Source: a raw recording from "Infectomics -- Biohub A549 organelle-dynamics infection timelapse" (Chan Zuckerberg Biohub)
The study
Live A549 human lung adenocarcinoma cells carrying fluorescent reporters were imaged over time on Mantis, a combined label-free and light-sheet microscope, in three conditions: uninfected, dengue virus (MOI 5) and Zika virus (MOI 5), with 81 fields each. The collection records cell and organelle dynamics during infection.

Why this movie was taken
It is one field of the uninfected control (well B2; no virus or vehicle added), for comparison with the infected wells. It was not chosen for what it shows and may be uneventful. Left: fluorescence, green = CAAX-mScarlet (plasma membrane), magenta = H2B-IFP (nucleus). Right: label-free phase of the same field, one plane. No channel reports infection. 11 frames, 120 min apart, from 5 h to 25 h after the other wells were infected (taking the archive's 'hours post perturbation' as the first frame); 0.260 µm per pixel. Fluorescence is a projection that may not span the cells' whole depth, shown with gamma 0.7 and fixed contrast; the brightest parts can saturate. Bleaching, drift and focus are not corrected. Fields of one well can overlap.

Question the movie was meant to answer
How do the shape, position, number and membrane and nuclear signals of uninfected cells behave over these 20 h, as a baseline for the infected wells?

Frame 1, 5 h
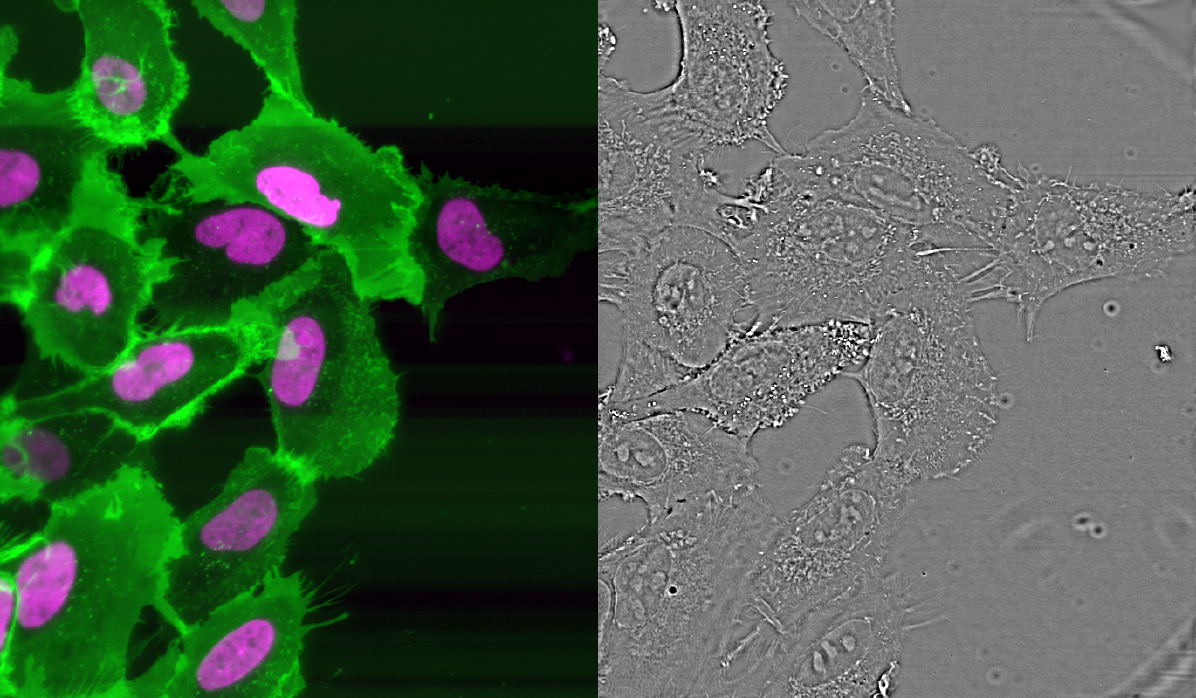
A549 cells are lung adenocarcinoma cells that adhere, crawl and divide as a loose epithelial sheet, usually doubling in about a day. CAAX-mScarlet is anchored by a lipid tail to the plasma membrane's inner face, so it outlines edges, protrusions and overlaps, with some on internal membranes. H2B-IFP is built into nucleosomes and reports chromatin and nuclear shape. With no virus added, these cells set the baseline for motility, division and death over 20 h.

At this point the cells form a healthy-looking, subconfluent island bordering open substrate. All the nuclei in view look interphase: none has condensed into mitotic chromosomes or fragmented, and phase shows intact nucleoli and granular cytoplasm, probably vesicles and lipid droplets. Cells on the free edge spread a broad, thin margin into the open space, while others keep spiky filopodia or retraction fibres, suggesting active adhesion and migration. Neighbours touch through ruffled, partly overlapping borders.

Reporter levels differ greatly between cells, probably reflecting expression: one nucleus is far brighter in H2B and carries a small bulge at one end, while its neighbour has little CAAX. Several nuclei are notched, some with CAAX signal in or over the indentation, possibly Golgi or endosomal membrane, or an overlapping neighbour in projection.

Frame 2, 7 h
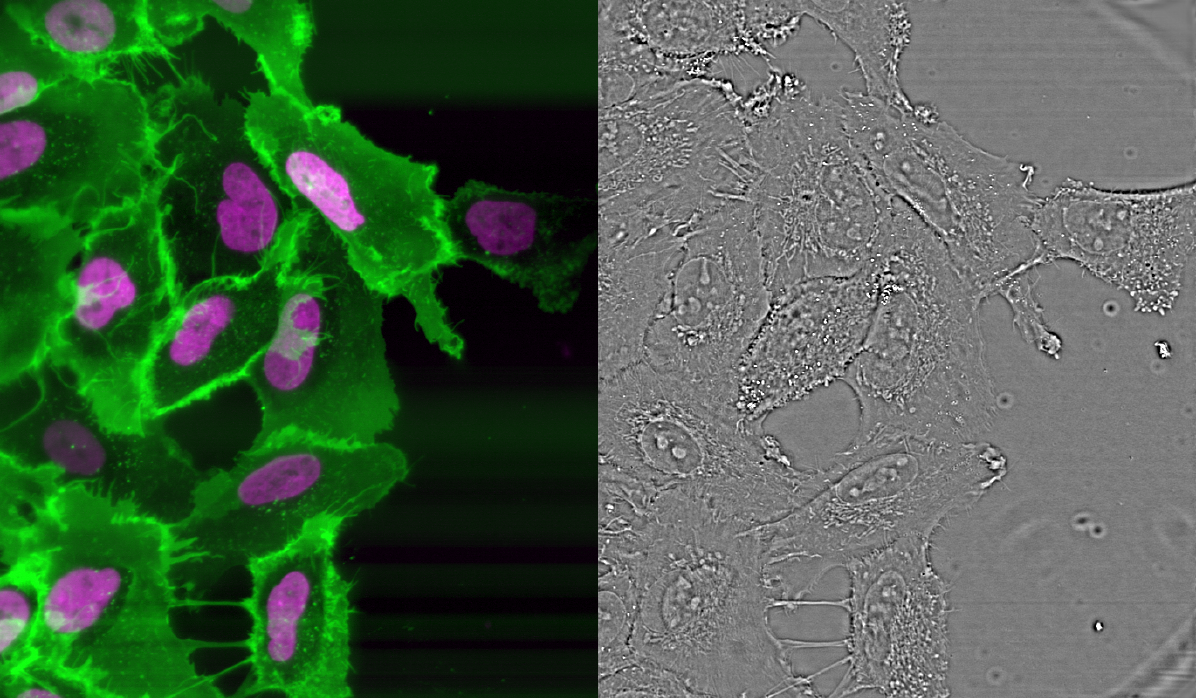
The cells crawl and exchange neighbours over these two hours, which suggests active actin-driven migration rather than growth in number: every nucleus in view is still interphase. Debris on the substrate stays put, so the movement belongs to the cells. The two lower edge cells carry their nuclei about 15 to 17 µm, roughly two-thirds of a nuclear length, one pushing a tapered front into open space. The other leaves a gap bridged by thin CAAX-positive strands, probably retraction fibres still anchored to its neighbour. The bright-H2B cell narrows and extends an arm into the open space, its nuclear bulge persisting.

In the middle, the spindle-shaped cell withdraws its long tail and becomes compact, probably as its rear adhesions release and actomyosin contracts.

The CAAX patch on the notched nucleus beside it has spread across the nucleus with a jagged, filopodia-like fringe. That favours an overlapping neighbour's lamella, or a membrane fold, over Golgi as its source, though a projection cannot show which membrane lies on top.

H2B dims by about a fifth to a third in most nuclei that can be followed, but by only a tenth in the dimmest one. Chromatin has not visibly changed, so this more likely reflects bleaching or reporter turnover.

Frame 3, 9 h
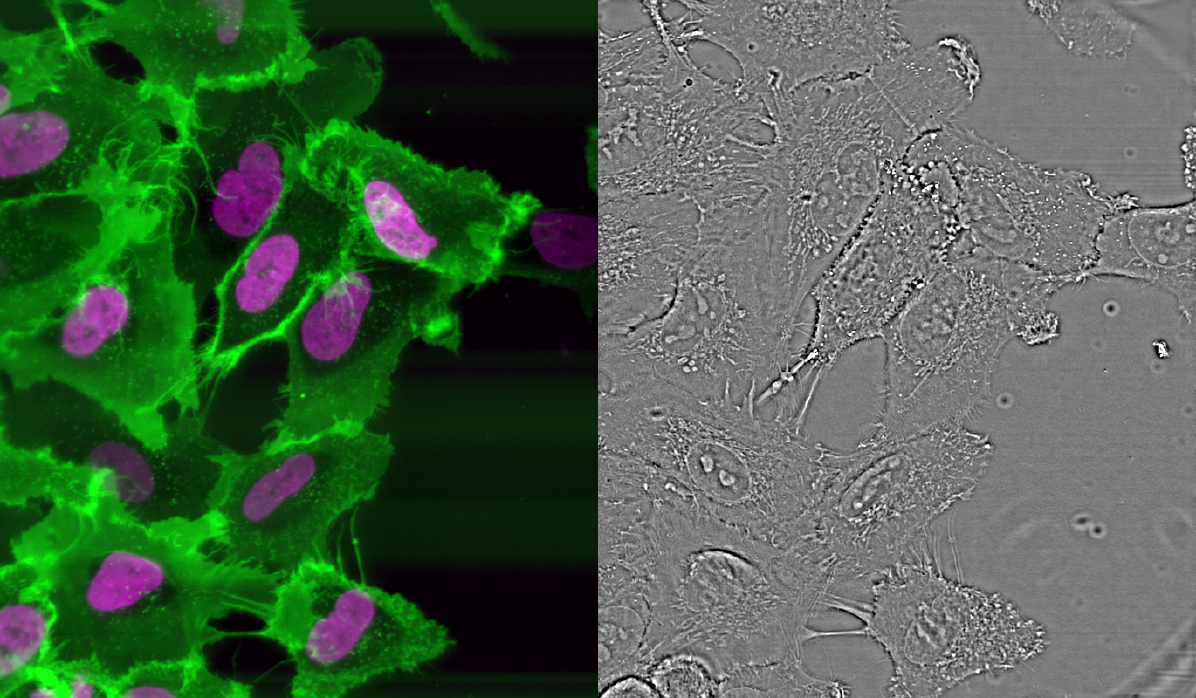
The island keeps migrating outward, with cells sliding past one another while still joined. The bright-H2B cell travels most of a cell's width into the open space, its nuclear bulge intact; its long arm is gone or shortened to a tuft whose owner is unclear. Behind it, the spindle-shaped cell carries its nucleus forward between its neighbours and draws out a tapered, fibre-trailing rear, so its earlier compaction was probably one phase of crawling.

The lower edge cell advances on a pointed front, while membrane strands still tether it to its neighbours.

The CAAX patch has withdrawn to one end of its nucleus, with fine fringes fanning from it, further support for a mobile overlapping edge. That nucleus has lost its notch, whereas the lobed one is more deeply indented, with a membrane strand ending there; probably shape changes under local force.

Two rounded cells appear at the lower border, cut off by it. One holds a compact H2B mass with a lobed, chromosome-like outline unlike any interphase nucleus, and a bright CAAX interface separates it from a second small H2B mass, so a division is probably under way. All fully visible nuclei remain interphase.

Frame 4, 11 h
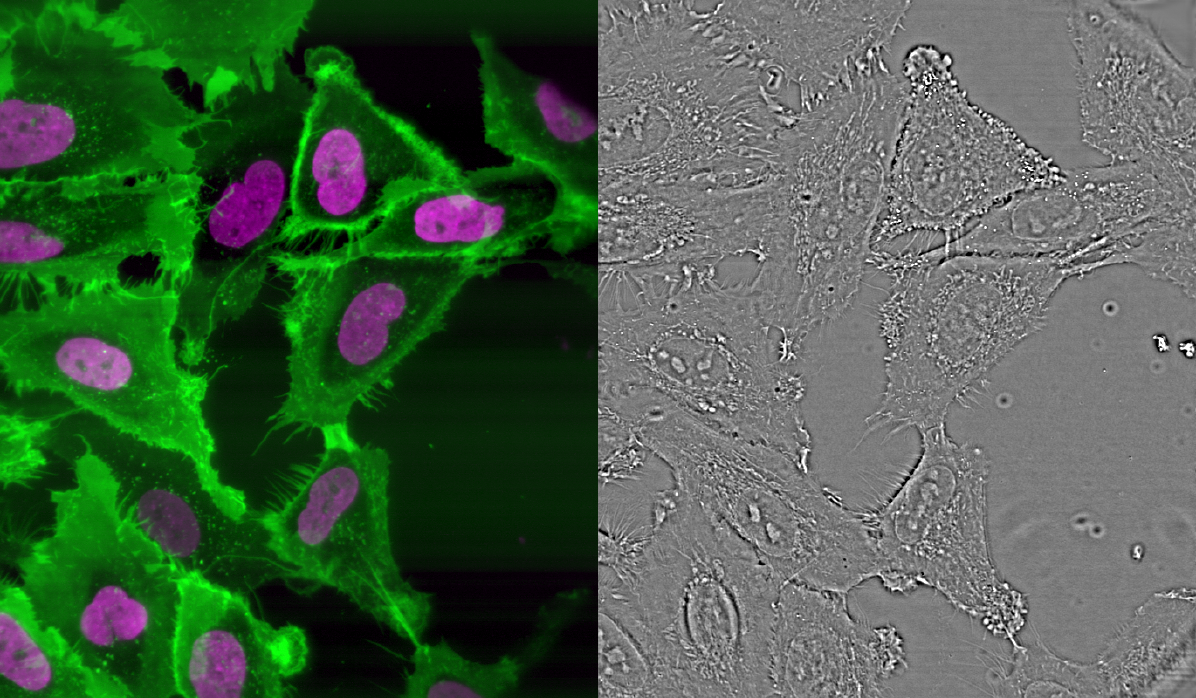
The cells rearrange their contacts, opening gaps inside the island even as the sheet as a whole keeps advancing: cells arriving at the upper right and lower border help reduce the open substrate slightly, from roughly 23% to 20% of the field. Locally, open substrate now separates the formerly notched cell from its inner neighbours. That cell and the edge cell below stay joined by one narrow CAAX-rich neck, and fine fibres along the gap suggest recently withdrawn margins. This edge cell draws out a long process toward a cell at the bottom. The lowest edge cell, which led with a pointed front, can no longer be identified with confidence.

The spindle-shaped cell has apparently slid past its low-CAAX neighbour to the free edge and become a taut triangle, while the bright-H2B cell, known by its bulge, stretches sideways to meet the neighbour beyond the gap.

The CAAX patch has left its nucleus as the cells separated, further favouring an overlapping edge, and that nucleus is indented again on its other side. The lobed nucleus keeps a shallower cleft, while another lower in the island becomes trefoil without breaking up, so this looks like deformation rather than fragmentation.

No mitotic figure is visible. The rounded cells are no longer identifiable, so the outcome of the probable division is unresolved.

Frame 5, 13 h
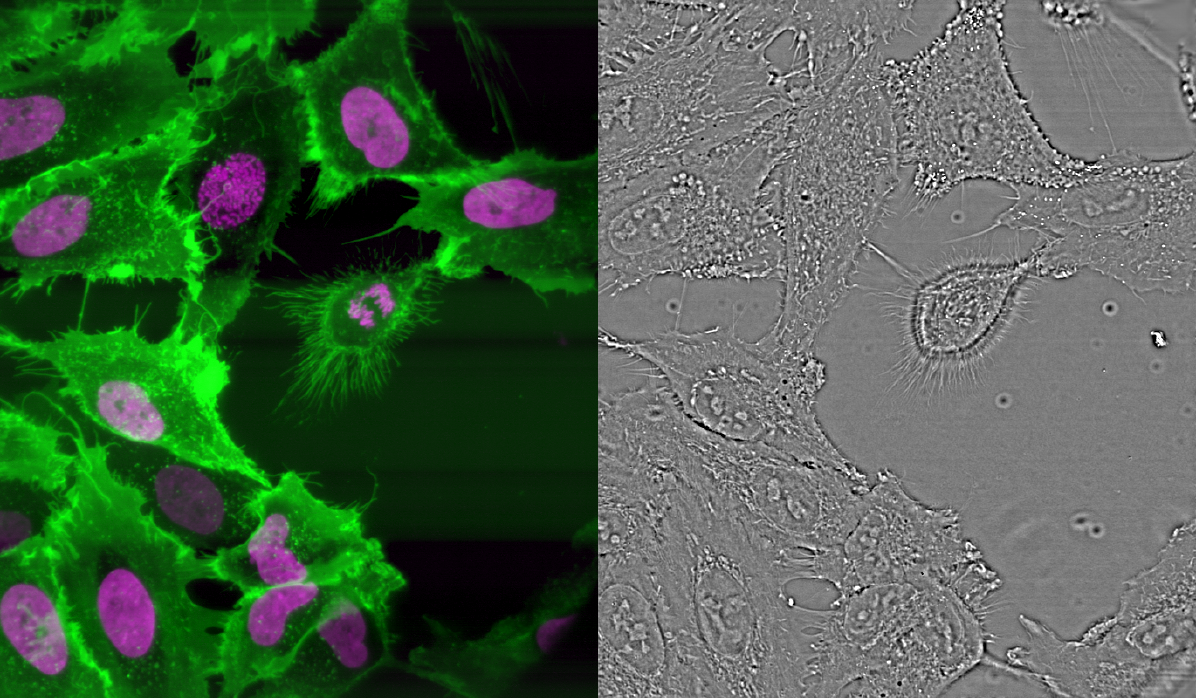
The first mitosis fully in view is under way: the formerly notched cell has left interphase since 11 h and is now probably in prometaphase. Its H2B has condensed from a smooth nucleus into clumped chromosomes around a dark centre, a rosette typical as microtubules capture and arrange chromosomes after the nuclear envelope breaks down. The cell body has drawn into a thick-edged teardrop, with dense CAAX-positive retraction fibres marking its former spread area. In other epithelial cells, cortical actomyosin contraction and osmotically driven pressure power this rounding (PMC4696517), as adhesions are taken down, while the fibres hold the cell in place and can help orient the spindle.

Its low-CAAX neighbour's H2B has turned coarsely granular in a still-oval nucleus, and phase no longer shows clear nucleoli, probably prophase.

The neck to the edge cell below is gone. That cell has moved inward against other cells, its nucleus bent where they crowd it. The trefoil nucleus is apparently smooth again, supporting reversible deformation.

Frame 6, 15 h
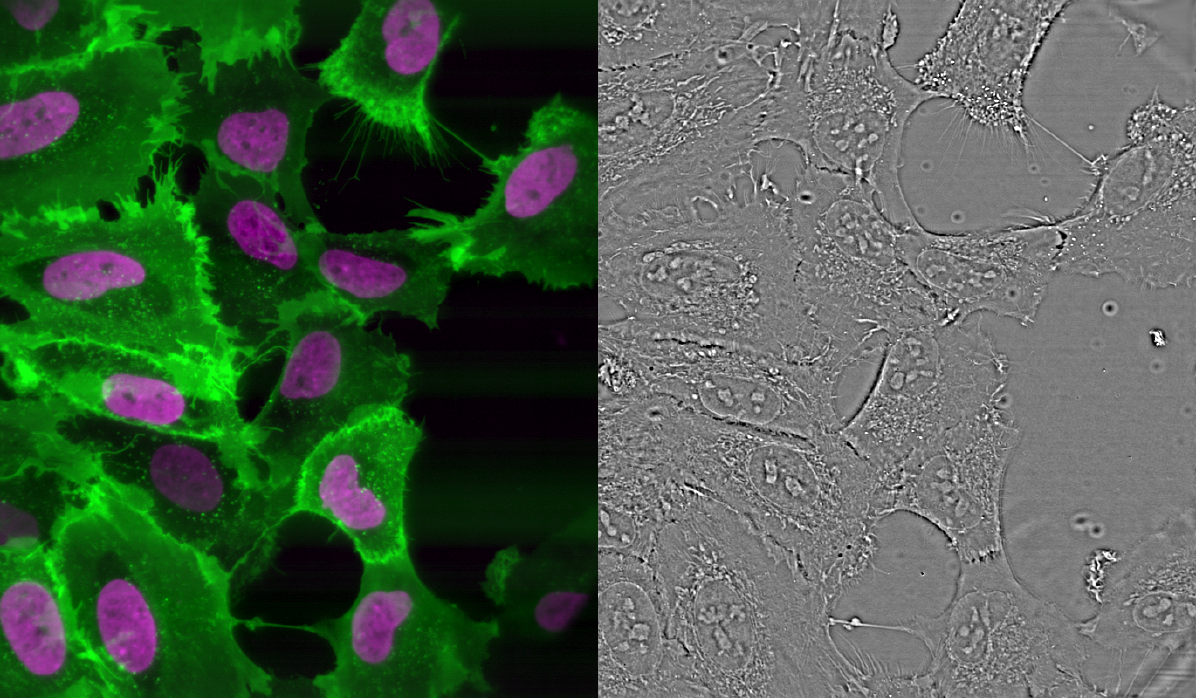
Both cells caught entering mitosis at 13 h have probably divided and returned to interphase. In the area they occupied, the rosette and the granular nucleus are replaced by four low-CAAX, smooth nuclei with nucleoli again visible in phase. That supports the prophase reading of the granular nucleus. Anaphase and cytokinesis fell between frames and the sister pairs are uncertain, so migration could account for one of the four. The dense retraction fibres are gone: the daughters have flattened and spread across former open substrate, touching neighbours, as rounded cells generally do when adhesions rebuild after mitosis.

Lower in the island, the crowded cells have pulled apart. A small hole has widened into a gap with smooth concave edges, probably contractile actin arcs, crossed by one thin tether. One edge nucleus remains kidney-shaped, with CAAX puncta in its notch, probably Golgi or endosomes. One of the three crowded nuclei can no longer be matched, but no fragmented nucleus suggests death.

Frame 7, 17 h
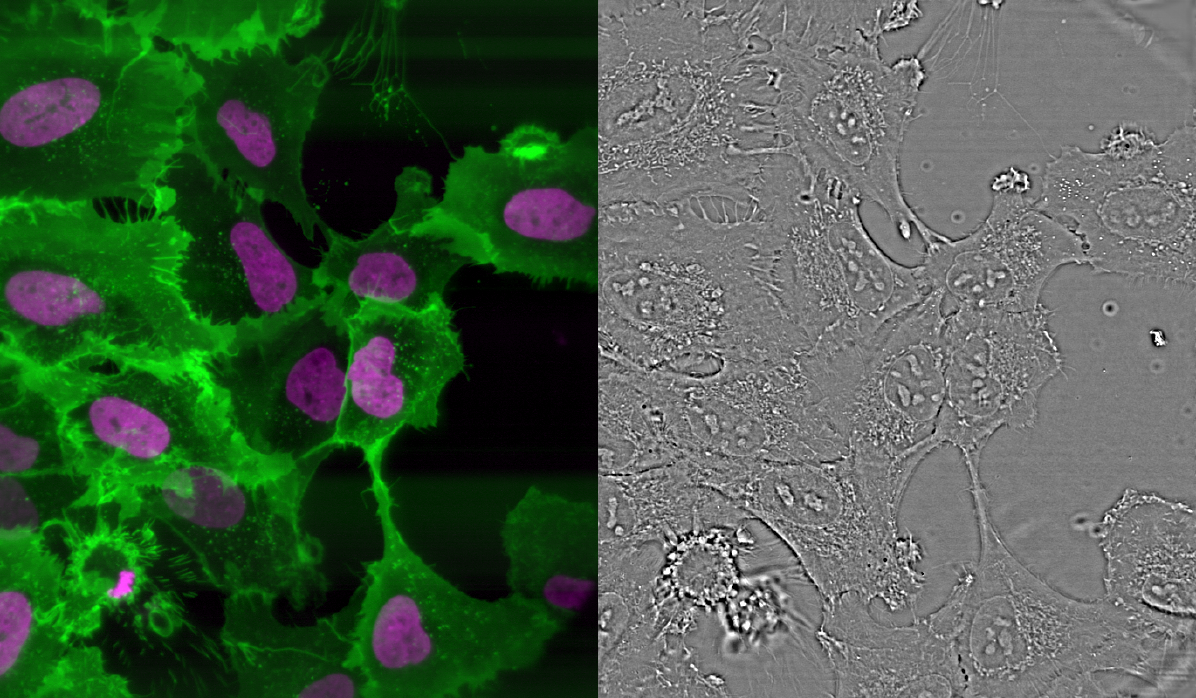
A cell in the lower part of the island has rounded and compacted its chromatin, either in mitosis or in death. Its large interphase nucleus at 15 h has given way to one small, intense H2B bar, about 9 by 5 µm, and its spread margin to radiating CAAX-positive retraction fibres. The bar could be a metaphase plate or one anaphase set, but phase shows two heavily blebbed masses, so apoptosis with pyknotic chromatin is also possible. Two separate CAAX outlines, with the bar inside one of them and facing the other, lean toward late division. The bar carries much less H2B signal than the nucleus did at 15 h, even allowing for some saturation, so the fluorescence projection probably misses part of the chromatin in so tall a cell, and a second chromosome mass cannot be excluded.

Next to it, a neighbour's CAAX-rich lamella slides over the low-H2B nucleus, apparently overlapping it. The kidney-nucleus cell travels about 30 µm along the free edge to press against a low-CAAX neighbour, while the cell below shifts only about 6 µm, so their broad junction is drawn into a long tether mainly by the first cell's movement. CAAX puncta still cluster at its notch, favouring Golgi or endosomes. The uppermost edge cell has crawled out of view, leaving retraction fibres stuck to the substrate. The four probable daughters remain interphase.

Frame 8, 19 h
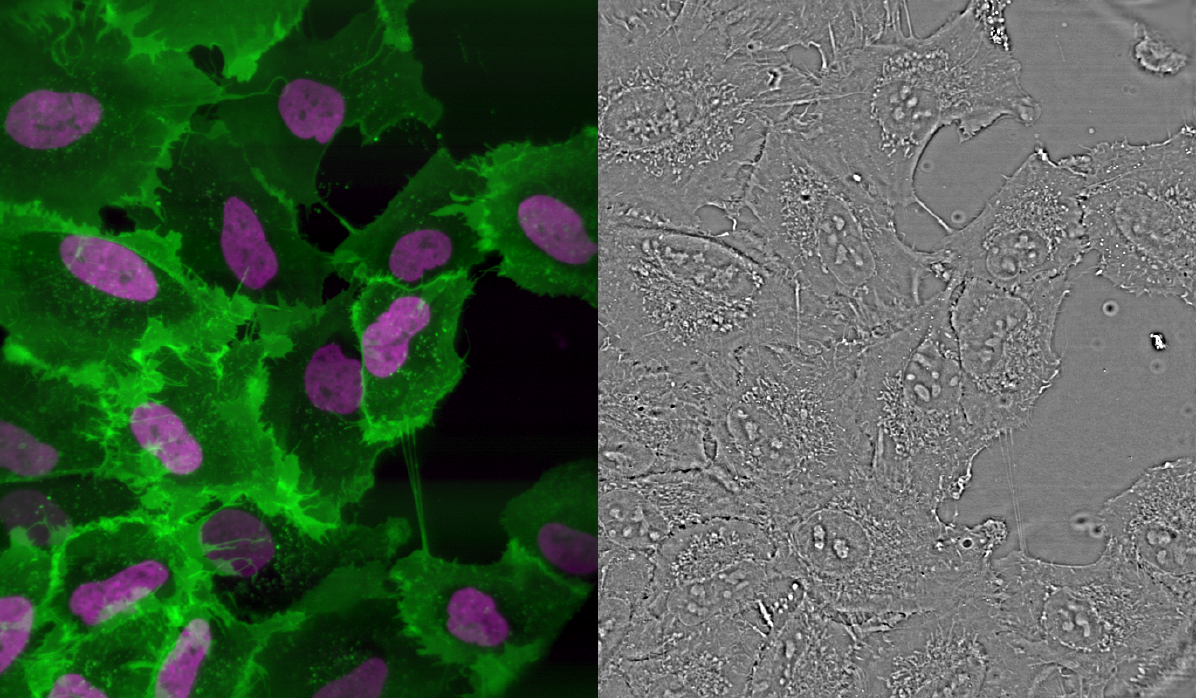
The cell that rounded at 17 h most likely divided rather than died. Its intense H2B bar is gone, and two elongated, smooth interphase nuclei now lie in or beside its territory within flat cells, with no condensed fragments or shrunken corpse. The two blebbed masses were therefore probably daughters in late anaphase or cytokinesis, when cortical blebbing is common; one chromosome set was probably missed by the projection. Separation was not seen, and cells have entered from below, so the sister pairing is uncertain.

The island is also re-spreading, and open substrate falls from roughly 16% to 12% of the field. Cells fill much of the lower gap, and a slit bridged by strands between two upper-left cells narrows to one small hole. An upper probable daughter extends a broad lamella over open substrate. The thick tether to the lower edge cell has thinned to a few parallel fibres as that cell moves outward, probably under tension. Finger-like CAAX strands now cross the rounder low-H2B nucleus, supporting a mobile overlapping margin.

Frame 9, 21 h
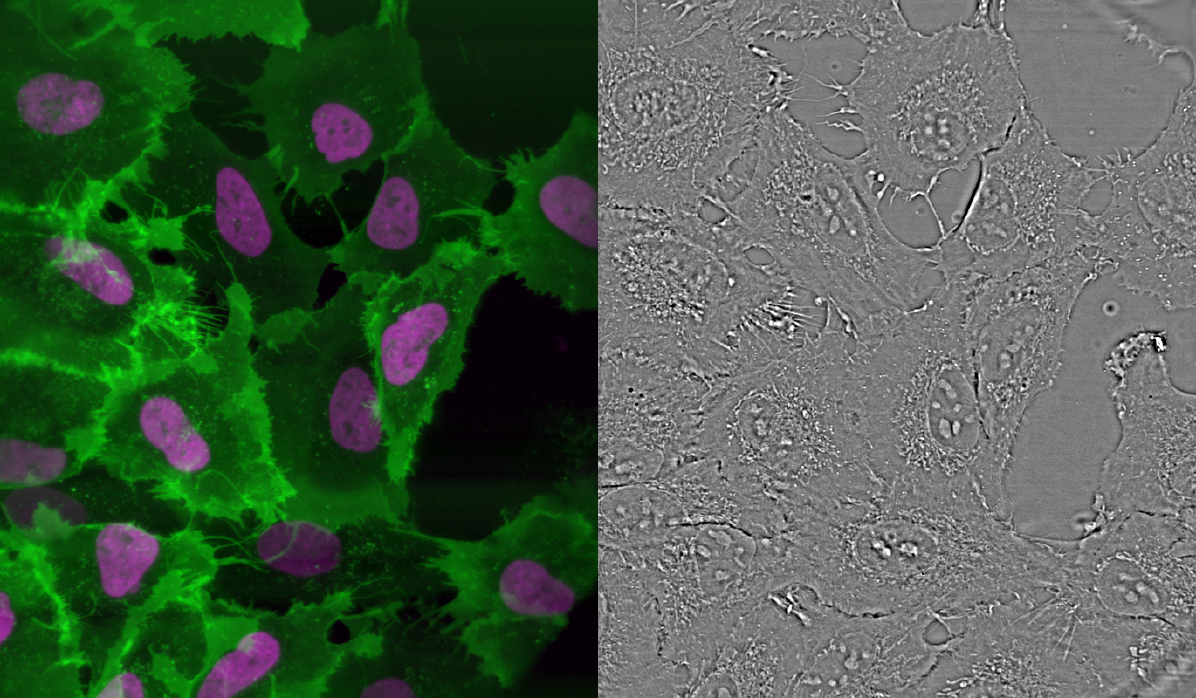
The island is remodelling its contacts without a visible division figure: no nucleus shows mitotic condensation, and phase shows no dying cell. One nucleus at the upper left has slightly coarser, patchier H2B and less distinct nucleoli, which could be very early prophase or ordinary variation. The low-CAAX cell beside the bilobed nucleus spreads downward to meet the low-H2B cell, which stretches sideways as its nucleus goes from round to oval, probably flattened along the cell axis. Together they close much of the lower gap. The stretched fibres to the lower edge cell are gone, so that tether has broken or been retracted as the cell moved farther out.

The bilobed-nucleus cell narrows to a CAAX-rich, tapered tail, and its fine fringe now touches its neighbour's nucleus, again an overlapping margin.

The upper probable daughter pulls in its broad lamella and leaves its left neighbour while spreading down over part of the gap beneath it, which shrinks by more than half. Two inner cells part across a comb of parallel CAAX strands, probably retraction fibres. A cell at the right border, faint in CAAX but clear in phase, advances into open substrate.

